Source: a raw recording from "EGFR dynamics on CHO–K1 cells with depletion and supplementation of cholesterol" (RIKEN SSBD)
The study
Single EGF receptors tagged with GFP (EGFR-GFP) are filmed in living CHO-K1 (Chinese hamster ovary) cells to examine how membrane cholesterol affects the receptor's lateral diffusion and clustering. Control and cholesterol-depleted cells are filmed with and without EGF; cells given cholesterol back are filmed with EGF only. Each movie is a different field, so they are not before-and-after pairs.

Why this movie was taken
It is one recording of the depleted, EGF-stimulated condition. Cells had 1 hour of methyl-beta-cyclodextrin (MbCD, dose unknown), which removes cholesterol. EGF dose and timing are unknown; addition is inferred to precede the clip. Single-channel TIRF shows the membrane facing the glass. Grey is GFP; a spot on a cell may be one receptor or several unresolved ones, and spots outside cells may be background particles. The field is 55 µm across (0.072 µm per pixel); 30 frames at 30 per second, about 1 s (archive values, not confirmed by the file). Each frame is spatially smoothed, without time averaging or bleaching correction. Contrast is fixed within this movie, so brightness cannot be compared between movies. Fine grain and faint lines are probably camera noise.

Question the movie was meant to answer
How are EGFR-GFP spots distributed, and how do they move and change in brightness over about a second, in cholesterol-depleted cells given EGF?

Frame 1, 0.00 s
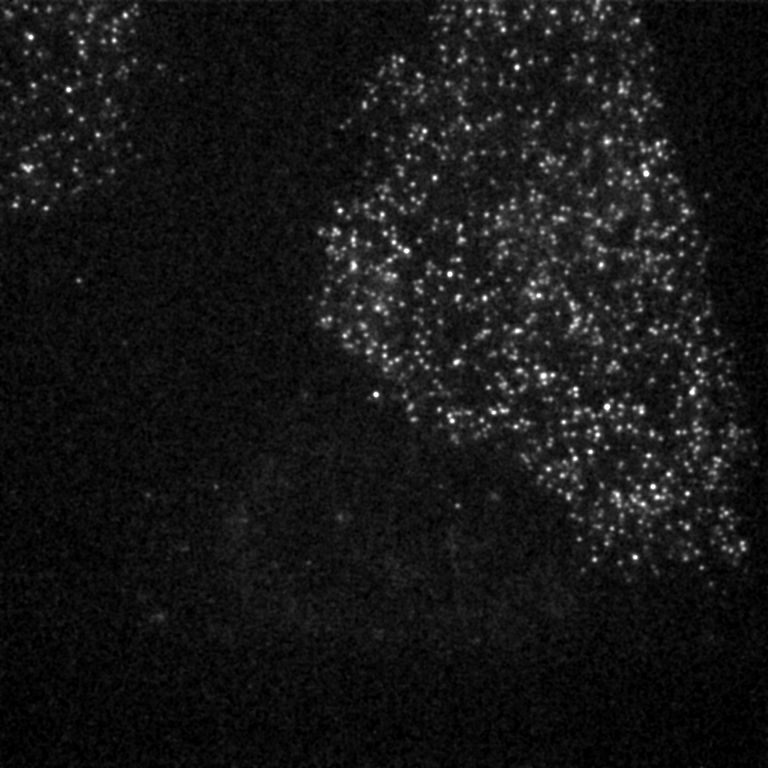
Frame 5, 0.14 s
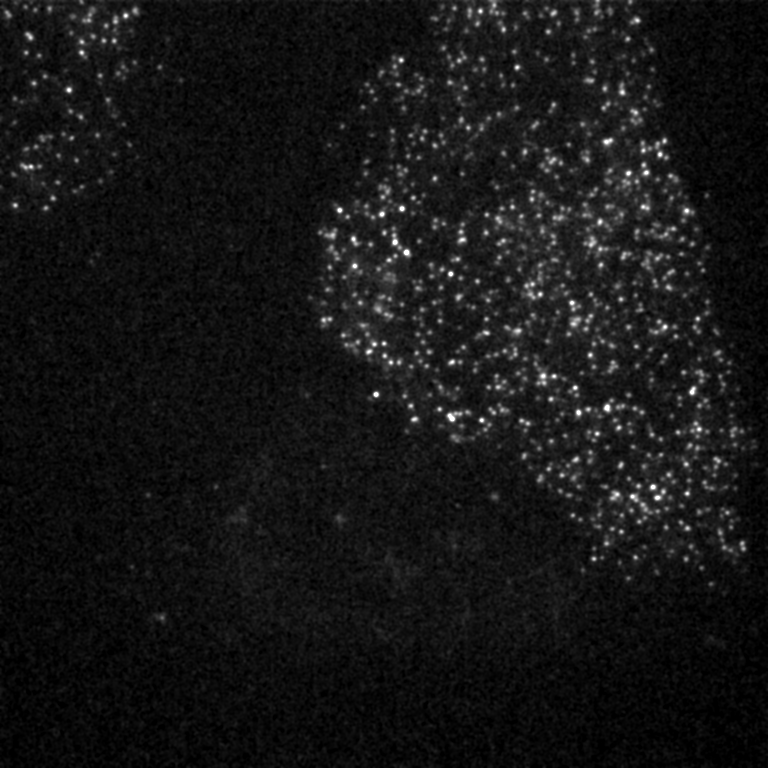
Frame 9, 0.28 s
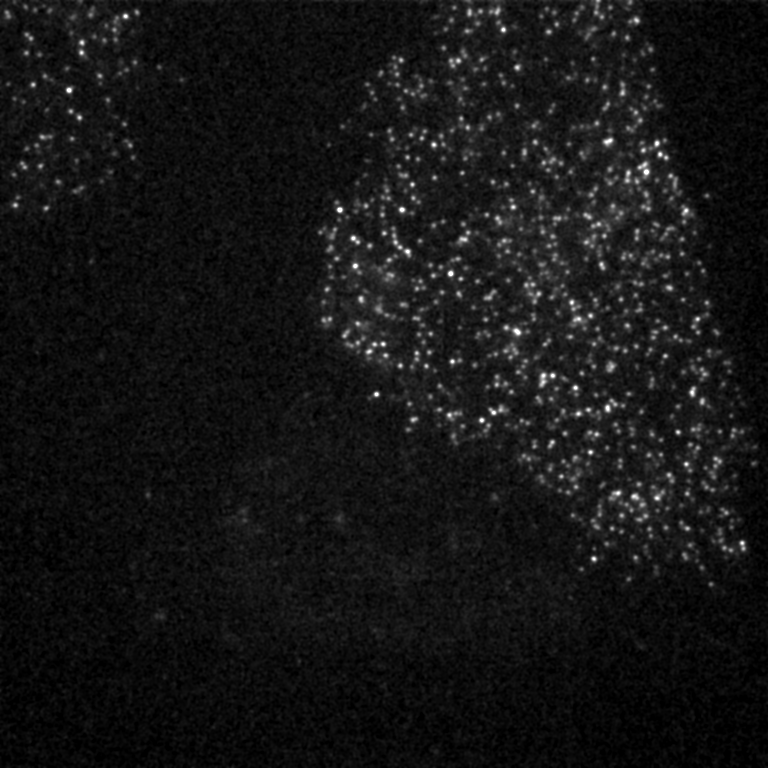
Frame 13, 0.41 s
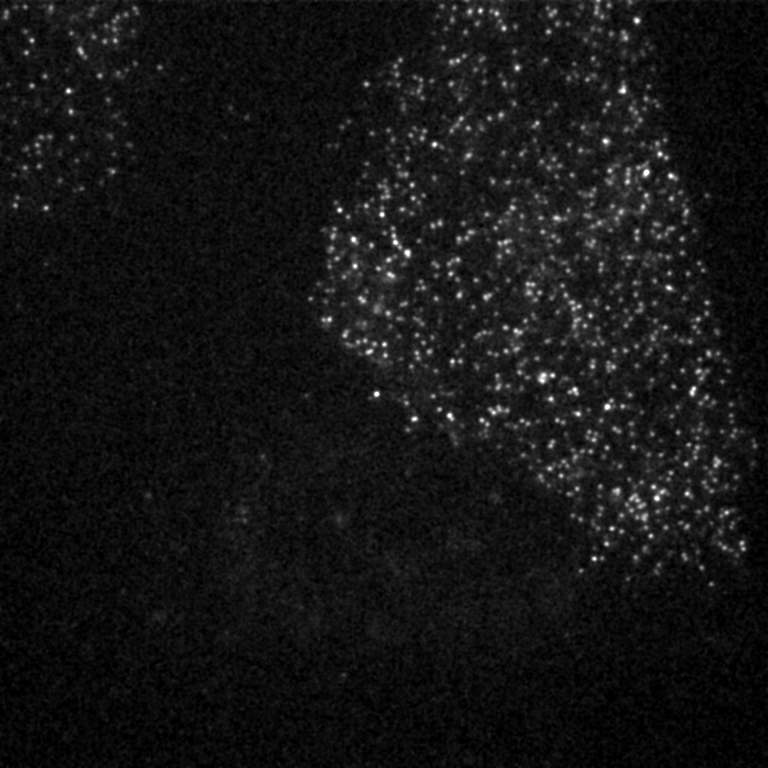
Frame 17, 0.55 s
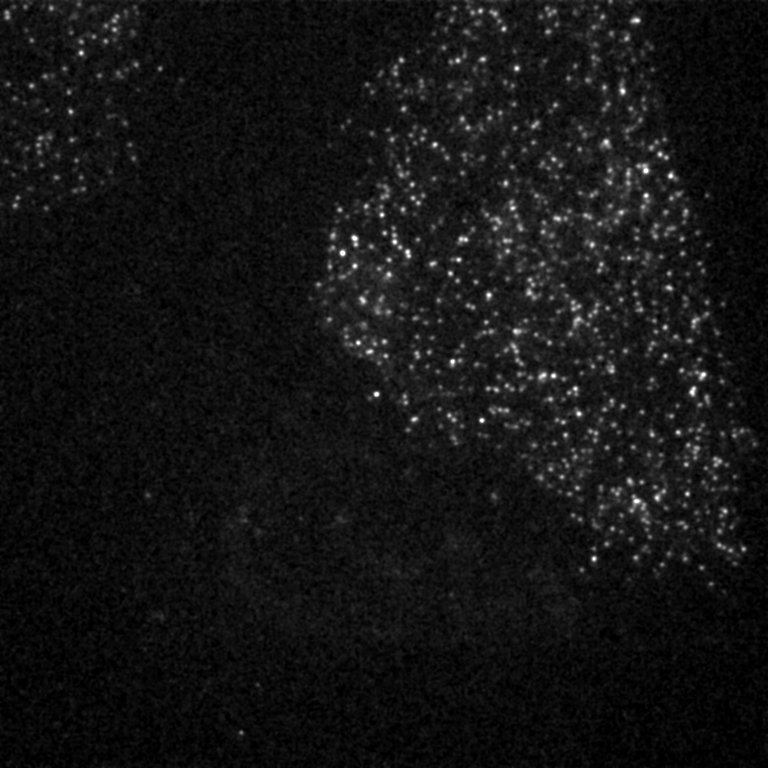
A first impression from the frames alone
Loss of spots from their starting places is front-loaded: a large early loss, then a long-lived held fraction that includes dim spots. Seen: the notes' measurements give a spot within 0.1 µm for 56% of starting spots after 0.14 s but still 30% after 1.00 s. The dimmer half goes from 46% at 0.14 s to 41% at 0.28 s and about a third at 0.41 s, so most of the loss comes in the first few frames. Known: one population with a constant loss rate would not slow down like this. Inference: there may be two populations, one quickly lost (mobile, briefly fluorescent or noise) and one held. If dim spots are mostly single receptors, holding does not need a large bright cluster, unlike the simple view that EGF slows receptors mainly by building larger assemblies. Blinking, false detections and loss of fast receptors to blur could produce the same curve.

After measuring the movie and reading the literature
EGF receptor spots differ widely in mobility
On cholesterol-depleted cells given EGF, receptor spots leave their starting places quickly at first and then slowly, mainly because some move while others barely do, and the barely moving ones include many about as bright as one GFP; the same happens in all six movies, so it is general EGF receptor behaviour.

EGF receptors on the glass-facing membrane do not all behave alike during this one-second clip. Of 906 starting spots, 77% still have a spot within 0.1 µm after one frame, 58% after four and 30% after a second; chance gives 2.4%. The reader's observation is right, and it survives removal of spots not seen again in the next two frames.

The decisive control, fixed cells, is not in the dataset. I simulated it instead. Fixed spots with this movie's brightness and fading stay put: 93% after one frame and 68% near one second. Rapid blinking of fixed spots comes closer (error 0.045-0.056) but predicts too few spots that move. By the fourth frame 27% of real spots have moved and 15% have vanished; in the bright half 24% have moved and only 7% vanished. Movement is the main cause of early loss. In the dim half vanishing also matters.

The reader's logic needs correcting. A single diffusing population also leaves quickly and then slowly, so a bent curve alone does not prove two groups. Fitted directly, one population fails in six of six movies. But two distinct groups are not shown either: a continuous spread of mobilities fits better in four of six.

Held spots, 383 of 906, include dim ones. Forty-one of them went dark in one clean step, losing nearly all their starting brightness, and 54-60% of held spots were below 1.3 steps. Many probably carry one visible GFP. Whether the receptor is alone is untested, because dark partners cannot be seen. Size still counts: 66% of spots above 1.6 steps are held against 44% at one step. So a large bright assembly is not required, but brightness and holding go together.

The pattern is general, appearing in five of five other movies. Held fractions are 40-45% in four movies with EGF and 18-24% in two without. With so few fields the permutation probability is 0.067 by movie, so the EGF link is suggestive here and relies on published work. Depletion shows no comparable mark, but one or two fields per condition cannot rule one out. Frame-to-frame noise is nearly independent in this movie, so processing is unlikely to have made the pattern.

Immobile, slow and fast EGFR-GFP states in CHO-K1 cells are published (PMC6076334), and immobile EGFR there is reported as 55% monomers before EGF and 39% after (PMC11548882). The source paper was not found. This is known receptor behaviour, seen again.

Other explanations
(a) Blinking of immobile spots: stronger than I first said. With chosen on/off rates (loss 2-4 per s) it fits at rms 0.045-0.056, better than one diffusing population (0.111) but worse than mobility models (0.019-0.028). It predicts 16-20% moved and 19-22% ended by lag 4; observed 27% and 15%. In the bright half only 7% ended while 24% moved. Some mixture is likely, especially in the dim half, where 23% ended. About 4% as main cause.
(b) False detections: off-cell density is about 1% of on-cell, and the one-frame exclusion leaves the bend. An off-cell spot of 8.6 SD was found within 0.1 µm in 30/30 frames, but it is the best of 10 stuck spots listed from this movie; others were found in 5-24 of 30, mostly dimmer ones. So weak spots do lose detections. Under 3% as main cause.
(c) One diffusing population: the reader's premise is incomplete, since Brownian return is itself non-exponential, and at lag 4 its fate split (57/35/8%) is near the data. It fails later: 0.18 and 0.10 at lags 16 and 28 against 0.36 and 0.29. About 3%.
(d) Confined single class: rms 0.117, rejected.
(e) Continuous spread rather than two states: not excluded and fitted better in 4 of 6 movies.
(f) Switching states: 0.030, not excluded.
(g) Large bright assemblies as sole holders: rejected by visible brightness only.
(h) Image processing: frames are contrast-scaled and spatially smoothed (sigma 1.2 px), with no time averaging. Off-cell noise lag-1 correlation is -0.007 here (white -0.033), so frame carry-over is small; it is higher, 0.099, in the cholesterol-return movie, where it could slightly inflate persistence. Smoothing merges close spots and the one-second excerpt hides slow release.

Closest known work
Nearest: PMC11548882 (opened): CHO-K1, EGFR-Halo; of particles in the immobile fraction 55.1% were monomers before EGF and 38.8% after. This is the dim-held claim in print. Differs: dye label, no MbCD.
PMC6076334 (opened): EGFR-GFP on the basal membrane of CHO-K1; immobile, slow and fast states with and without EGF; EGF lowers D from 0.11 to 0.051 µm2/s. Differs: no cholesterol change.
PMC4648588 (opened): free, confined and immobile EGFR, immobile tied to clathrin pits.
PMC6650801 (opened): EGFR-eGFP in CHO slows with EGF without brighter mobile species; suggests binding to fixed structures or bleached aggregates.
PMC10170156 (opened): ligand-bound EGFR more confined/immobile; fixed-cell control.
PMC4919887 (opened): MbCD 1 h with EGFR tracking, two mobility groups.
PMC6481046 (opened; review): says Orr et al. saw near-complete confinement after depletion. No such effect is visible here without EGF (0.18 control, 0.24 MbCD), with one field each.
What is left as new: only the same pattern in these particular depleted, EGF-treated cells.

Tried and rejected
Pair-count correlation fits were discarded: close spots exclude each other, so counts fall with radius and all models fitted badly; in those fits two populations hardly beat one except in control without EGF. The stuck-spot survey crashed after two movies. The stratified fit giving about 60% held for both dim and bright halves used a coarse grid (steps of 0.15), so equality is not claimed. Its f=0 column was limited to D of 0.05 or more and is not a fair one-population test; checks are. The claim that two classes beat a continuous spread in control without EGF was withdrawn after a check. One-step spots are selected for going dark, which favours single-GFP spots; steps spread from 10 to 21 SD.

